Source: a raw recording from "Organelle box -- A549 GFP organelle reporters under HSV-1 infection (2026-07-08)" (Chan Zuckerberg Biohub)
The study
Live A549 human lung adenocarcinoma cells, each well carrying one GFP organelle marker, were left uninfected or infected with mCherry-tagged herpes simplex virus 1 at MOI 3 and imaged on a spinning-disk confocal every 3 h.

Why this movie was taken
It is one of 18 uninfected control fields for the TOMM20 marker (wells A2, D2), to set beside 32 infected fields (wells B2, C2). No virus was added here. Top left: GFP-TOMM20, mitochondrial outer membrane, a maximum projection that may not span the cells' whole depth. Top right: label-free phase reconstructed from brightfield, one plane. Bottom left: the virus's mCherry channel, one plane. Bottom right: Hoechst (DNA), one plane. Seven frames, 0 to 18 h after virus was added to the infected wells; 0.351 µm per pixel. Fluorescence is shown at gamma 0.7 with fixed contrast; the brightest parts can saturate. Bleaching, drift and focus are uncorrected. Cells can move, divide or detach unseen between frames, and fields of one well may overlap. The field was not chosen for what it shows.

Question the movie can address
Without virus, what happens, if anything, to the mitochondrial marker, the nuclei and the cell layer over 18 h?

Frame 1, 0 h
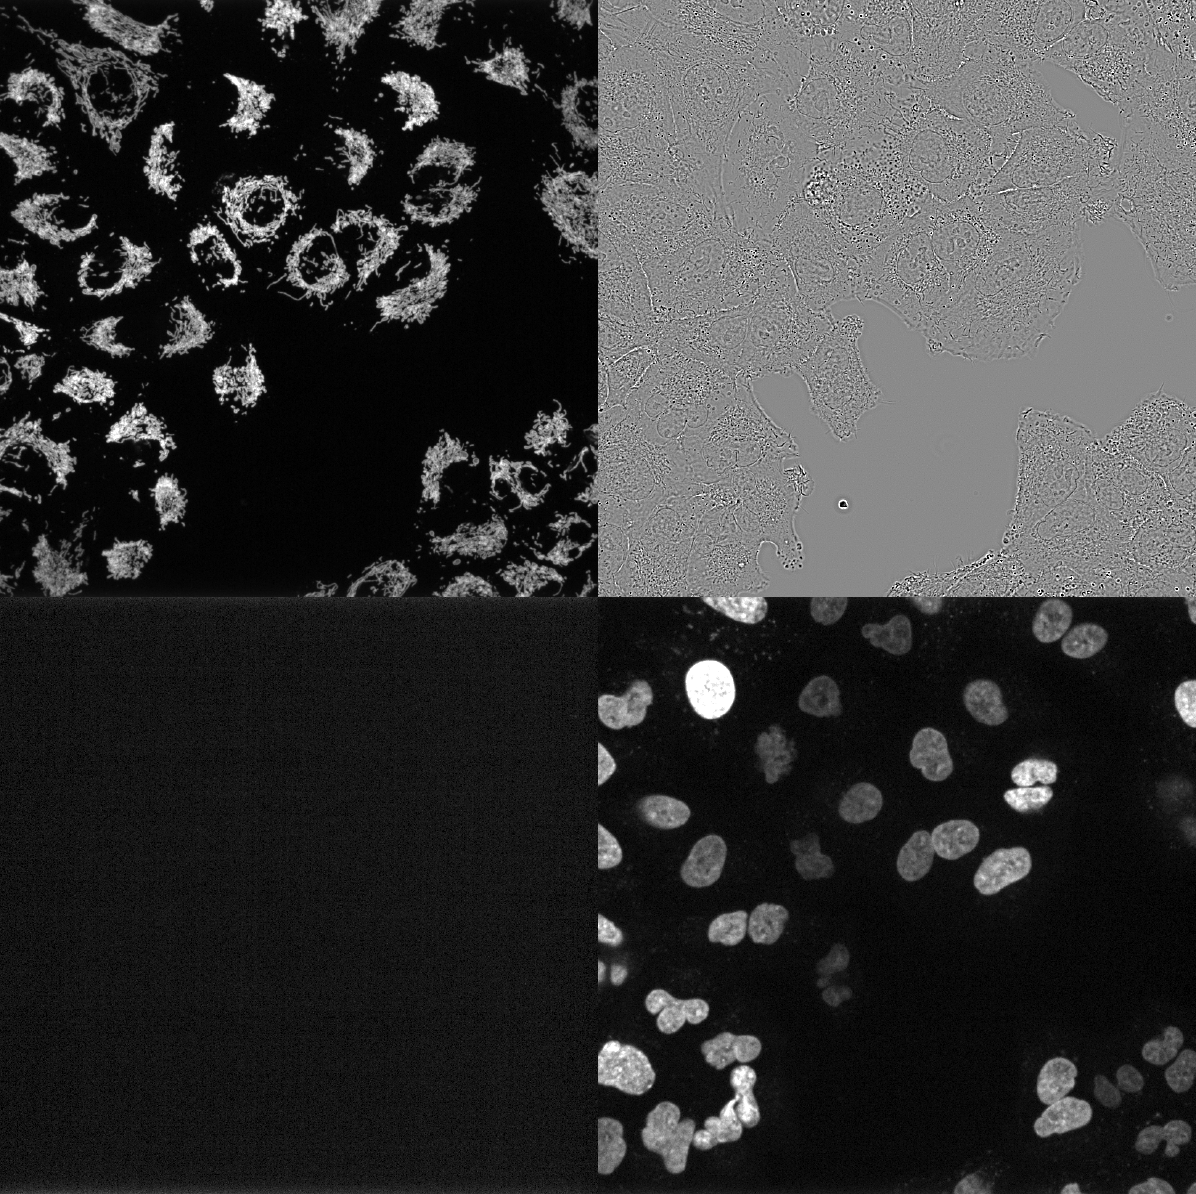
These A549 cells are lung carcinoma epithelial cells that spread flat, adhere to one another and keep cycling. Each carries GFP-TOMM20, a receptor subunit of the import complex in the mitochondrial outer membrane, so the marker outlines mitochondria whether or not they are respiring. Mitochondrial shape reflects a balance of fusion and fission, and motors on microtubules set position. In other work, HSV-1 remodels both mitochondria and nuclei; this uninfected field shows what culture, growth and repeated imaging do alone.

At the start the mitochondria are mostly healthy-looking: threads and short rods packed around nuclei as rings or one-sided crescents, probably gathered near the microtubule-organizing centre. A few cells have shorter, rounder pieces. The thin outer cytoplasm, which phase shows extending well beyond the mitochondria, holds few of them. The layer is incomplete, and cells bordering the open gap spread broad lamellae into it.

The nuclei are already abnormal in places. Many are smooth ovals, but several are lobed or look like clusters of pieces, and one is large and very bright. At the gap's left margin two bright, lobed nuclei, each beside its own compact TOMM20 clump, are joined by a thin strand of DNA, probably sisters whose chromosomes did not separate cleanly. Faulty divisions of this kind in an aneuploid line are a likely cause of the lobing, though a single plane can separate connected lobes. The mCherry channel is empty, as expected without virus.

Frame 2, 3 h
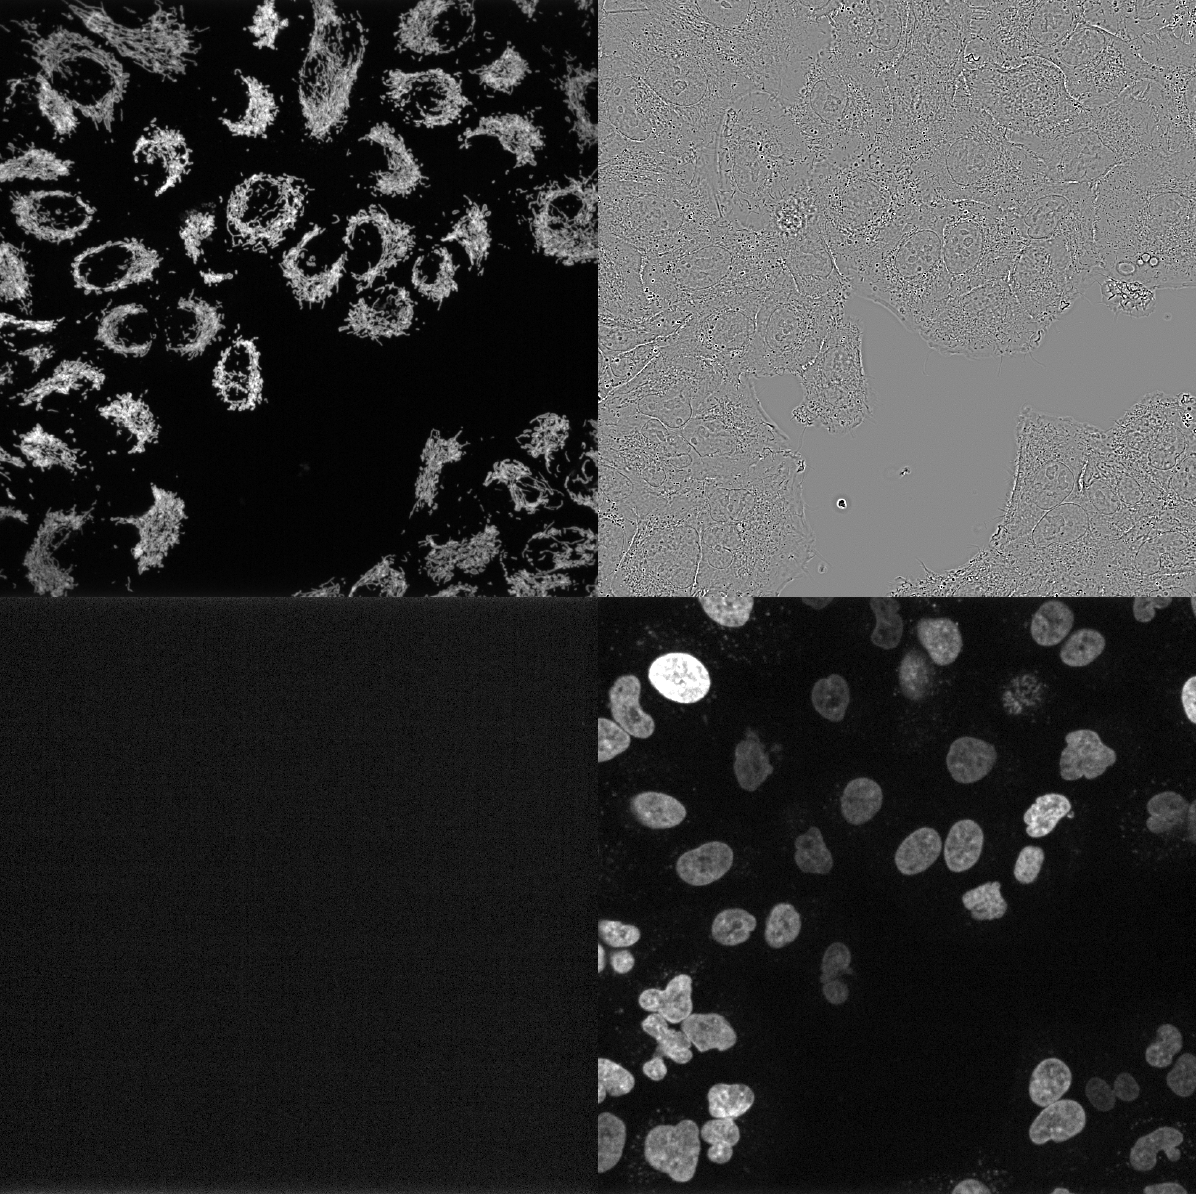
The cells keep migrating and cycling without virus, and their mitochondrial networks are reshaped rather than lost. The upper arm of the gap has closed as cells spread into it, while the margin facing the largest bare area has barely moved. A rounded, granular body now sits at the gap's upper edge with no TOMM20 or Hoechst signal, so it is probably debris rather than a living cell.

The two bright, closely pressed nuclei near that edge, probably sisters, have moved apart on either side of the same cell border. Below them, an edge cell has probably gone through all of mitosis within 3 h: two small nuclei, each with its own TOMM20 network and about half the Hoechst signal, replace its single large one. Another nucleus, above them, has become a cluster of separate chromatin specks, most likely chromosomes condensing in early mitosis, with mitochondria still ringing it.

At the left margin the nuclei joined by a DNA strand now lie beside one continuous TOMM20 network in what looks like one lamella, where there were two clumps. Cytokinesis has probably failed, leaving a binucleate cell; in other human cells, DNA held in the cleavage furrow can have this outcome (PMC5192180), but two overlapping cells remain possible. Another cell, entering from above, carries long parallel threads. Lobed nuclei persist, so they are not just passing mitotic shapes.

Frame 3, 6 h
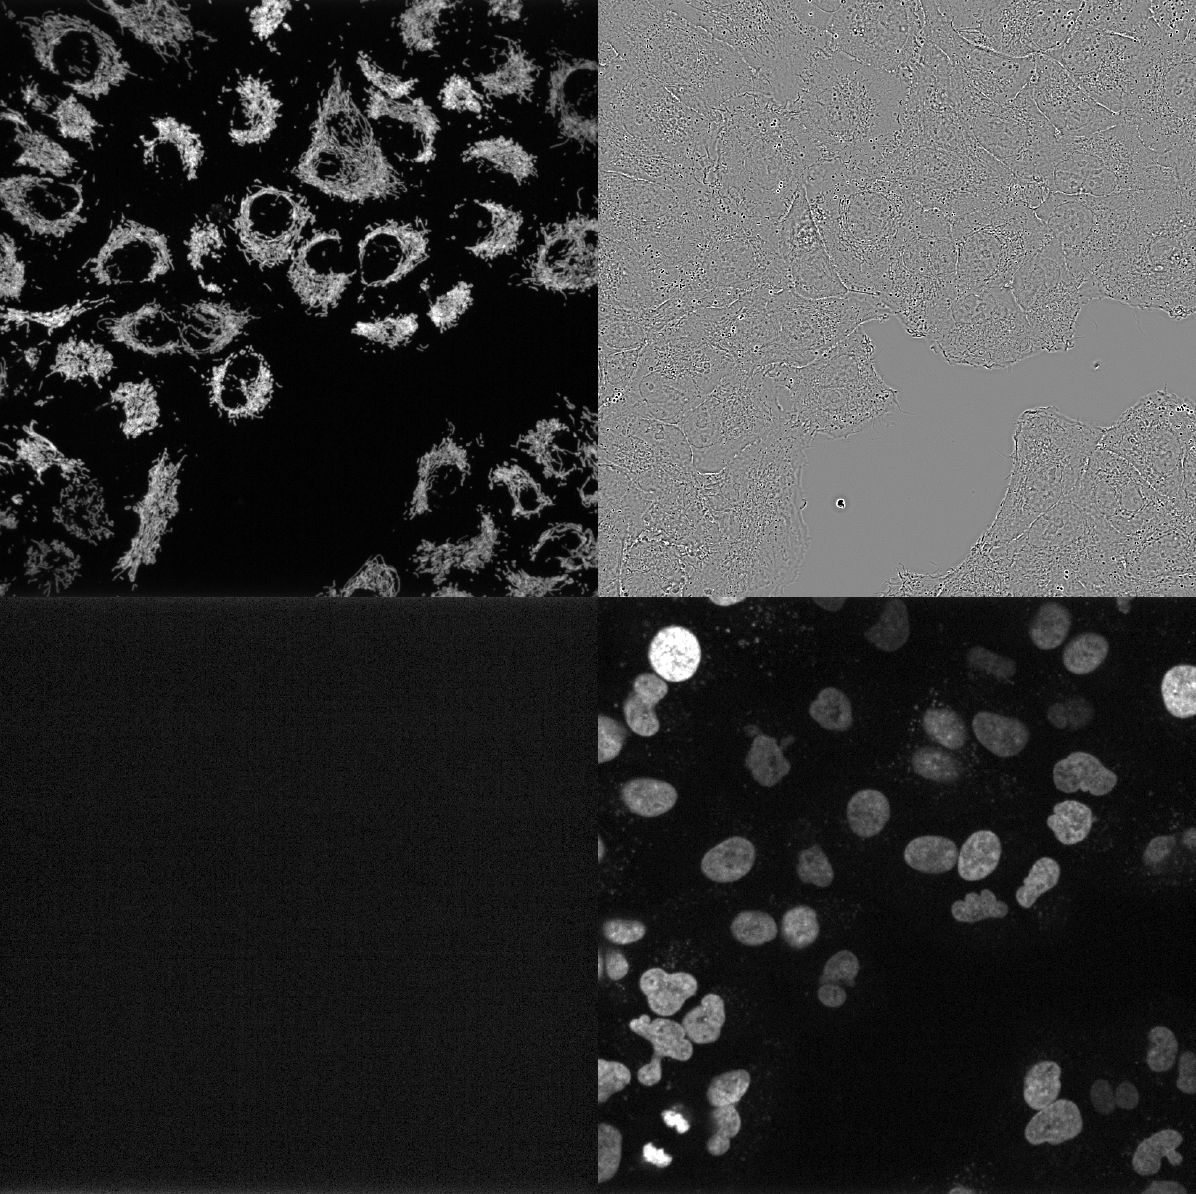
The uninfected cells are still dividing and sharing out their mitochondria. Near the lower left, two compact, intensely Hoechst-bright chromatin masses lie where a large lobed nucleus stood at 3 h, marking late anaphase or early telophase. So an irregular nucleus does not stop a cell from reaching chromosome separation. Two loose TOMM20 networks of short pieces, dimmer than their neighbours, flank them, one per mass. In other cells, mitotic kinases activate the fission protein Drp1 (PMC8186483), and short dispersed pieces are easier to share between daughters. This cell's network was already dim at 3 h, about two-thirds of the field's typical brightness; loosening and spreading probably explain the further fall to about 0.4.

The cell with condensing chromosomes at 3 h has probably divided too: two dim nuclei now flank its place, with smaller separate mitochondrial clumps where its ring was.

The long-threaded cell has migrated deeper into the layer, carrying its two nuclei about 30 µm in one network. Elsewhere some rings have collapsed into compact bands, so these arrangements are changeable. Edge cells have filled a small notch and pushed modestly into the gap, and the rounded body there is gone, consistent with debris.

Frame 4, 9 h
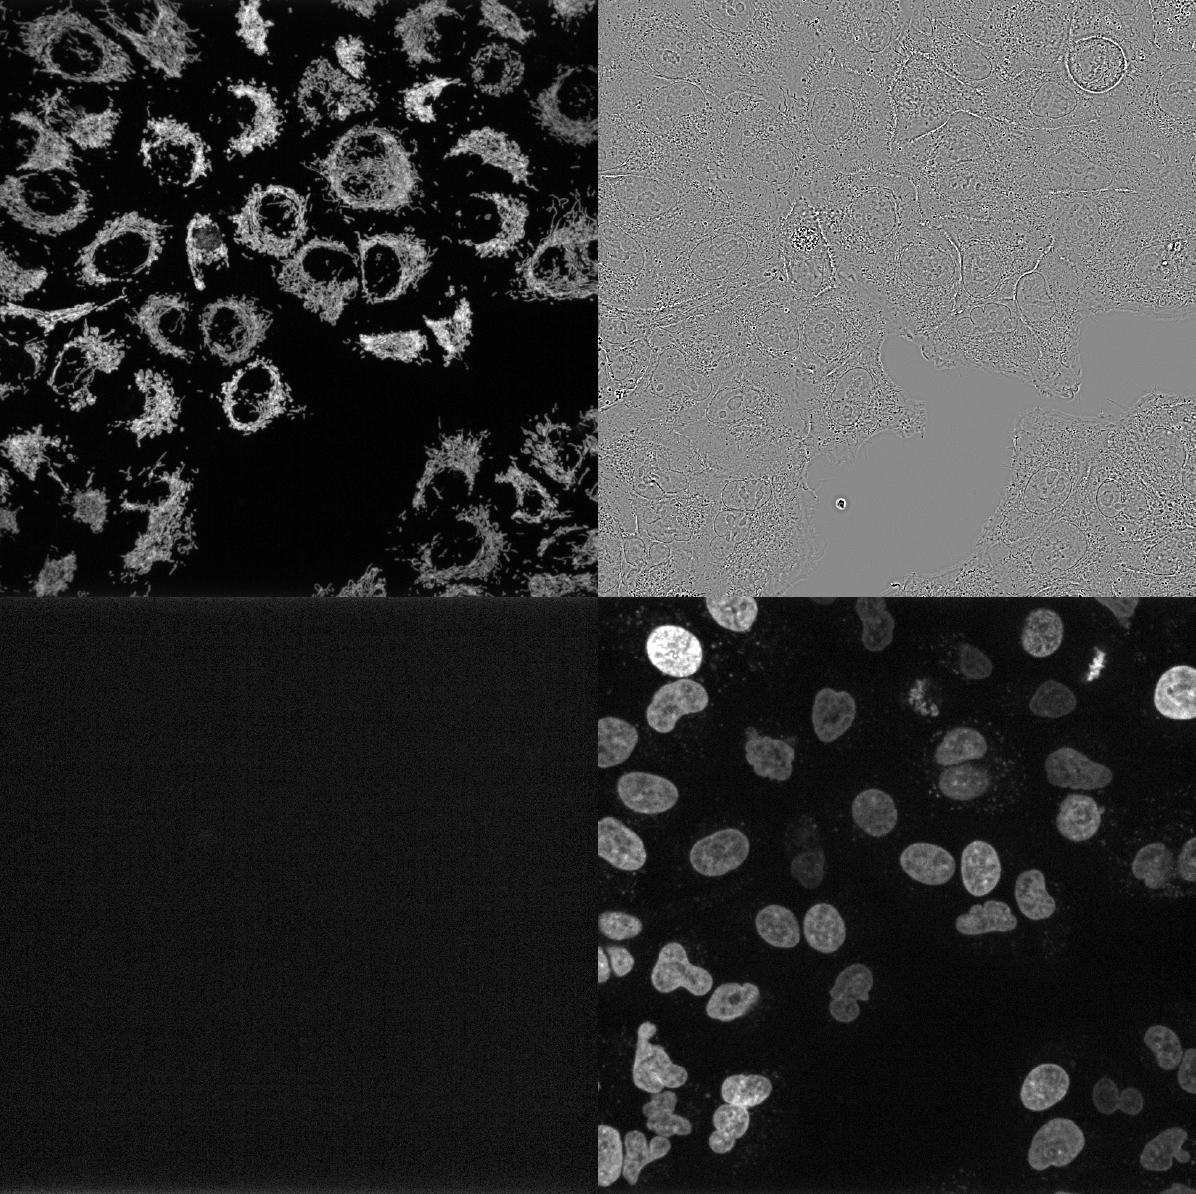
The uninfected cells keep cycling, and the division caught at 6 h has finished. Each daughter now has a decondensed but strongly lobed nucleus and a compact, still dim TOMM20 clump. So lobing can arise as the nucleus re-forms, perhaps through uneven chromosome segregation or envelope assembly, and TOMM20 regathers within 3 h.

Near the top, another cell has rounded up around a metaphase plate seen edge-on, its TOMM20 now short, dim pieces around the spindle region. A nearby cell with chromatin specks and dispersed mitochondria may be in prometaphase, but it is flatter, so abnormal chromatin remains possible.

The binucleate cell has stopped elongating: its threads now form a round network around and over both nuclei.

One small cell above the gap has a dimmer nucleus beside a granular vacuole with diffuse GFP- and Hoechst-channel signal, probably autofluorescent degradative material, hinting at stress or engulfed debris. Edge cells have pushed lamellae forward, narrowing the gap's neck without closing it.

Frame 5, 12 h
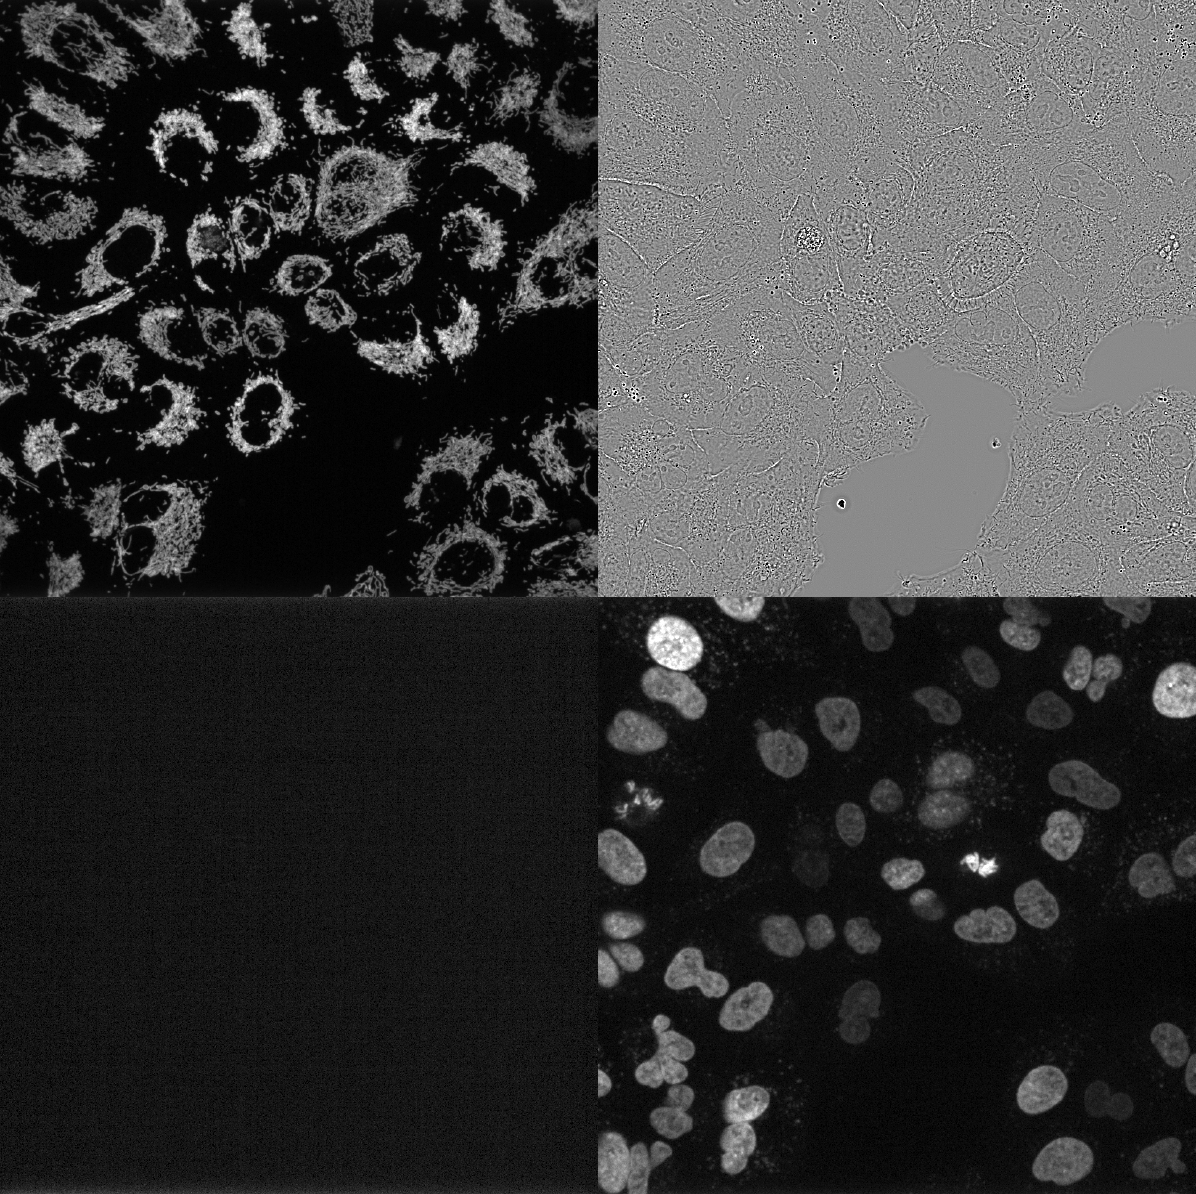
The uninfected cells keep cycling: around and above the gap's top edge, three intact nuclei have each been replaced by a pair of small ones, so three divisions probably began and ended within 3 h. Each daughter already has its own TOMM20 network, often a small ring of threads, showing that inherited mitochondria quickly regather. The metaphase cell seen at 9 h has also apparently divided, leaving one oval nucleus and one lobed one.

Beside two of these new pairs, a nucleus that was smooth at 9 h is now compact mitotic chromatin. Its cell has retracted to an oval with a fringe probably made of retraction fibres, and its mitochondria are shorter and looser around the chromatin. At the left, another nucleus has become condensed specks in a flat cell with dispersed mitochondria. The similar speckled nucleus at 9 h has given way to a smooth one, favouring mitosis over lasting damage, though its sister is unclear.

Edge cells have met across the neck, splitting the gap in two. The binucleate and vacuolated cells persist, both retaining mitochondria.

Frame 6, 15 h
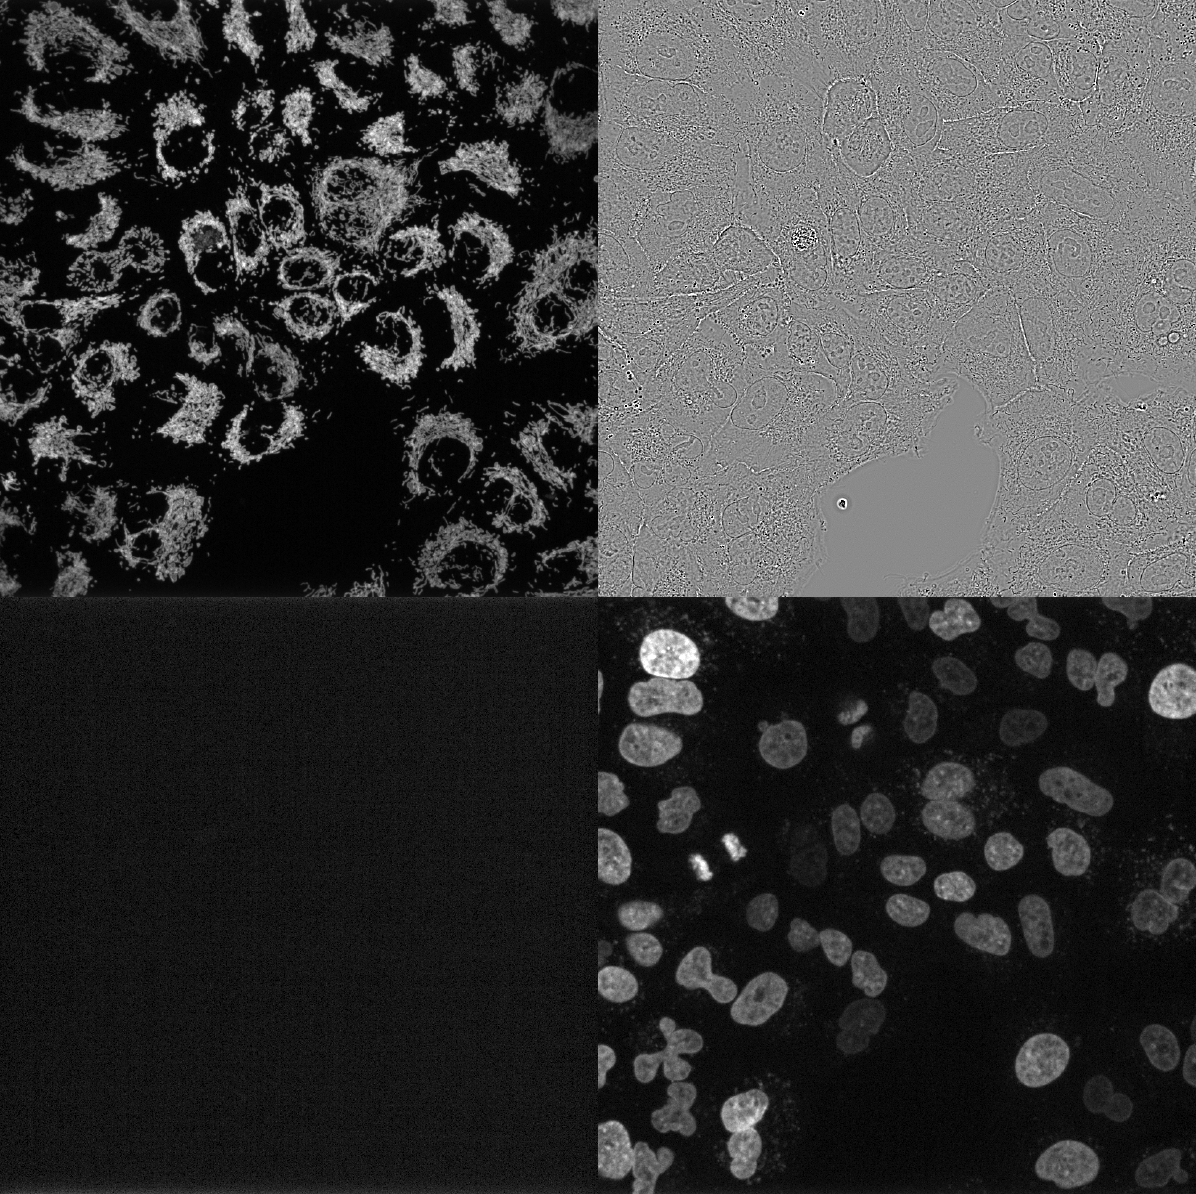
Without virus the cells are still dividing, and two are now caught separating. At the left, a smooth interphase nucleus has become two compact chromatin plates within 3 h, marking late anaphase or early telophase. Its TOMM20 has changed from a dense ring into two loose, still-touching networks of short pieces, so mitochondria have been allotted before the nuclei re-form. Near the top, paired rounded cells hold small condensed nuclei and sparse fragments, probably telophase or cytokinesis.

The compact mitotic cell from 12 h has apparently given rise to two small round nuclei about 21 µm apart, each with a TOMM20 network. The speckled nucleus has been replaced by two nuclei, one clearly irregular, supporting mitosis with imperfect nuclear re-formation. Just above the gap, four small nuclei occupy the place of three, suggesting another division.

Spreading and added cells have nearly sealed the smaller gap and shrunk the larger one. The multilobed, binucleate and vacuolated cells persist with mitochondria intact.

